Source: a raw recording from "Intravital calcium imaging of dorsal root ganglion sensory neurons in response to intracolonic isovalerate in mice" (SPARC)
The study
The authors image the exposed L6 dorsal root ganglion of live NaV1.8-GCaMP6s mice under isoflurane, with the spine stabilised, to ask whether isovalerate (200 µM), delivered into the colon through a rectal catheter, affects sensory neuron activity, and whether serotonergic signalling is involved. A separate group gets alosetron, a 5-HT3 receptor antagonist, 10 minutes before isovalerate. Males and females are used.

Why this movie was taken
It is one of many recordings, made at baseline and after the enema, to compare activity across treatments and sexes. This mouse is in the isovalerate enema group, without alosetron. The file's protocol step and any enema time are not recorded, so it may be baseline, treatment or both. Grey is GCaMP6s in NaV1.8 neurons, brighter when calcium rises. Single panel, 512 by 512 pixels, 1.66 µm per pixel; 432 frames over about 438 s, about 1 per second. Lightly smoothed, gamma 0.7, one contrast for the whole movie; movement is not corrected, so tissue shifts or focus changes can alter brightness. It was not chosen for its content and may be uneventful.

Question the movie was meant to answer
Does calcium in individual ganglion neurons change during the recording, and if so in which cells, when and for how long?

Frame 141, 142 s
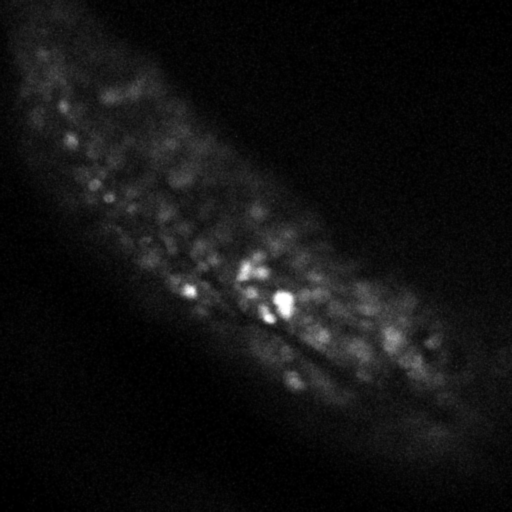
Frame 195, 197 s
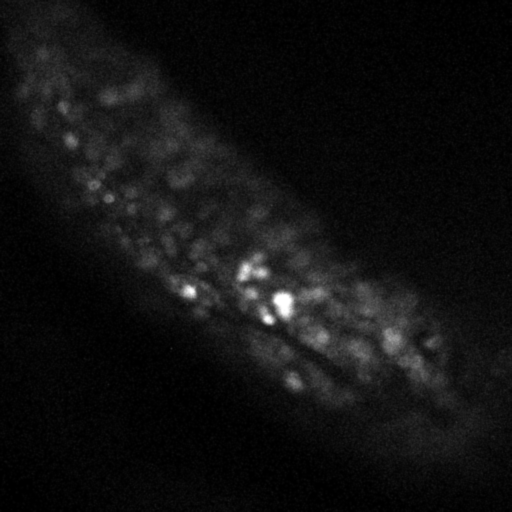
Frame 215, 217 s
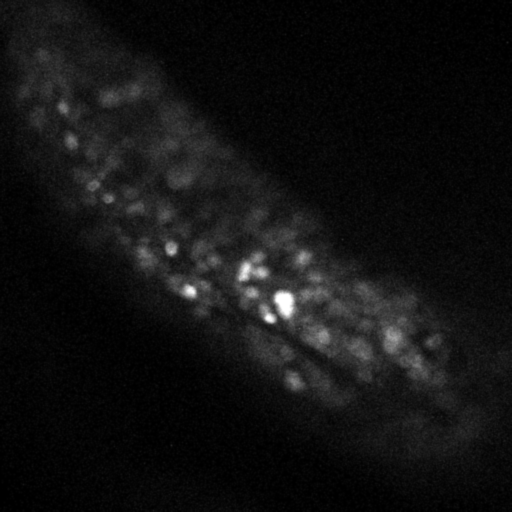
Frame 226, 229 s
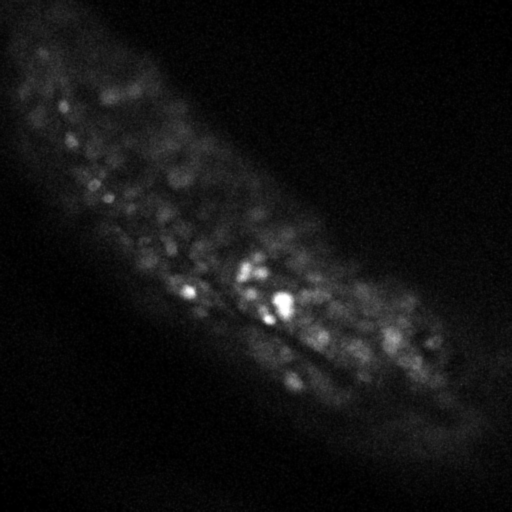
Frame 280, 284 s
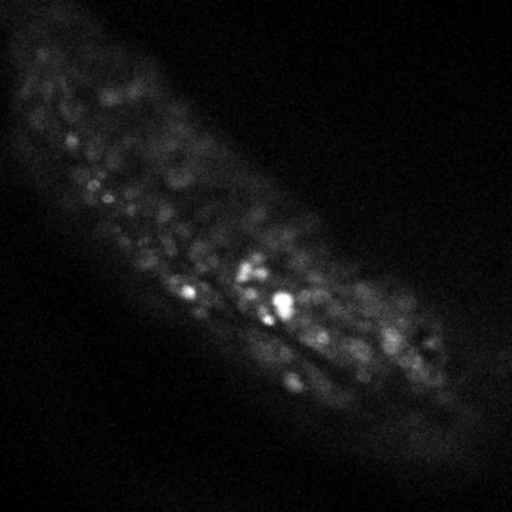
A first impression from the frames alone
Collective recruitment of neighbouring NaV1.8 neurons in an otherwise independently firing ganglion. Seen: more than a dozen somata rise at about 204 to 229 s, the strongest four to seven times rest. The soma about 210 µm away stands out at 217 and 225 s and is nearly gone at 229 s. The notes' timing shuffle gave at most 16 active cells against about 20 here. Known: sensory somata have almost no synapses on one another, so spatially clustered co-firing needs a shared peripheral event, glial or chemical coupling, or a local vascular or mechanical trigger. Inference: the staggered onsets and different durations suggest a shared trigger without a shared spike pattern. The enema time is unknown, so the trigger cannot be assigned.

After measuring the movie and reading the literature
A burst of co-activity in sensory ganglion neurons
For about 25 seconds, 17 of 157 measured cell regions in a live mouse's sensory ganglion became active nearly together; this is real and not movement, but the cells were scattered rather than neighbours, and what set them off is untested.

What cannot be tested comes first: the enema time, gut and bladder pressure and any handling were not recorded, and no vehicle movie is available. The cause of this event is therefore inference.

The event is seen. Sensory ganglion cells have few direct contacts (established), so joint firing implies something shared. After gamma inversion, alignment and neuropil correction, 17 of 46 active regions (157 in all) begin a calcium transient in frames 201-217. Eleven start within six frames; 400 time-shifts of each cell gave at most nine. The result survives other windows and thresholds and removal of busy cells. Silent regions stay flat (+0.3%), strong inverted events are absent, cells can be seen switching on, and breath-by-breath tissue displacement shows no extra jerk. The data are one optical plane, about one frame per second, lightly smoothed and gamma-coded. These can blur timing and distort size, but cannot make separate cells rise together; no projection or splicing is involved.

The interpretation is only partly supported. Recruited cells are no closer than random active cells (225 against 224 µm, p=0.52). The four strongest are tightly packed (91 µm, p=0.0015), but were noticed first and tested afterwards. The same test failed in the same ganglion's second recording (630 µm, p=0.84) and in JCAN-9-6e; two others were suggestive at wider spacing. An apparent spread from the first cell disappeared once duplicate regions were merged.

Bursts recur robustly in that second recording (18 of 163 regions) and in a second isovalerate mouse (11 of 195). Two more movies, one after alosetron, are weak, and one of these fails at a stricter threshold. So the robust count is 3 of 5 movies, 2 of 4 mice. In the second mouse tissue shifts just before the burst, as gut movement or handling would cause; in the main movie it does not. Cells shared between the two recordings of the first mouse are explained by their activity rates.

The likeliest account (about 65%) is shared peripheral input, perhaps gut, bladder or enema. Colorectal afferents are sparse and mostly unclustered in L6. A local trigger for the core is possible. The nearest opened paper, PMC12140901, describes clustered firing after nerve injury, absent in normal mice. What would be new is unprovoked bursts in uninjured L6, which is not shown. The record already reports isovalerate-driven activity, and a review gives 6.5% responding neurons in males; the original paper was not readable. Sound measurement, probably ordinary biology.

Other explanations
1. Local ganglion trigger (small-vessel motion, chemical or glial coupling), at least for the core, about 18%. For: 4 strongest within 91 µm, p=0.0015 post hoc. Against: whole group unclustered, p=0.52; no spread from the first cell (rho 0.32, p=0.22); tight core absent in the same mouse's larger burst; the one measurable dark stripe, presumed a vessel, kept its width (11.46, 11.65, 11.34 µm before, at onset, during; sd 0.22). Small vessels are not measurable.
2. Handling of skin, tail or leg, or lighter anaesthesia, about 12%. For: any L6 field would respond. Against: breathing not visibly changed, with few intervals. Not separable from a gut event.
3. Chance, about 3%. Against: exceeds shuffles at all but the 3-frame window, where it equals the maximum.
4. Motion, focus or analysis artefact, about 2%. Against: silent regions +0.3%, no strong inverted events, cells seen switching on. In JCAN-2-3h, silent regions fell 3.3% with a wide spread (-9 to +4%), so motion is less well excluded there, though rises reach dF/F 6.4.

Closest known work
Nearest opened: PMC12140901, clustered firing of adjacent DRG neurons after nerve injury, triggered by vessel movement. Same: sporadic co-firing of about 8-30 neurons in vivo. Different: injured ganglia, adjacent cells, never seen in sham or normal mice; here uninjured L6, scattered as a group. Left as new: only that similar-sized bursts occur in uninjured L6 ganglia, and that only if they were not evoked.
PMC6513768 (opened): ex vivo L6 colorectal afferents driven by distension or shear, most classes unclustered. Same: many L6 somata driven by one gut stimulus. Different: ex vivo, known stimulus.
PMC13257258 (review, opened): source group's isovalerate-responsive neurons; no synchrony in passages read.
PMC11017743 (opened): peripherally generated spontaneous DRG activity in vivo; says imaging allows coordinated firing to be examined, no such result in passages read.
PMC6824308 (opened): intracolonic irritants raise colonic afferent and spinal signalling; no in vivo DRG synchrony in passages read.
PMC11024818 (abstract only): satellite glia not time-locked to neuronal firing in naive mice.

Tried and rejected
Whole-group clustering: p=0.52 here, 0.39, 0.73 and 0.07 elsewhere, 0.04 in the weak JCAN-13-2f burst. Earlier tests were mixed for the main event: p=0.05 with 10 cells, 0.42 for pair distance, 0.03 for nearest neighbour against all regions, 0.11 against active ones (duplicates not merged, which inflates closeness). Spread from a first cell: an apparent rho 0.46 and, in JCAN-2-3h, 0.61 vanished after merging duplicates (0.32, p=0.22; -0.27, p=0.39). Breathing change: none; an apparent pause was scan aliasing. Stripe width: no change, no positive control. Fixed assembly: Fisher p=0.007 for one pair, gone under a rate-weighted null. Shared onset near frame 200 in two mice: other movies peak at 90, 291, 342.

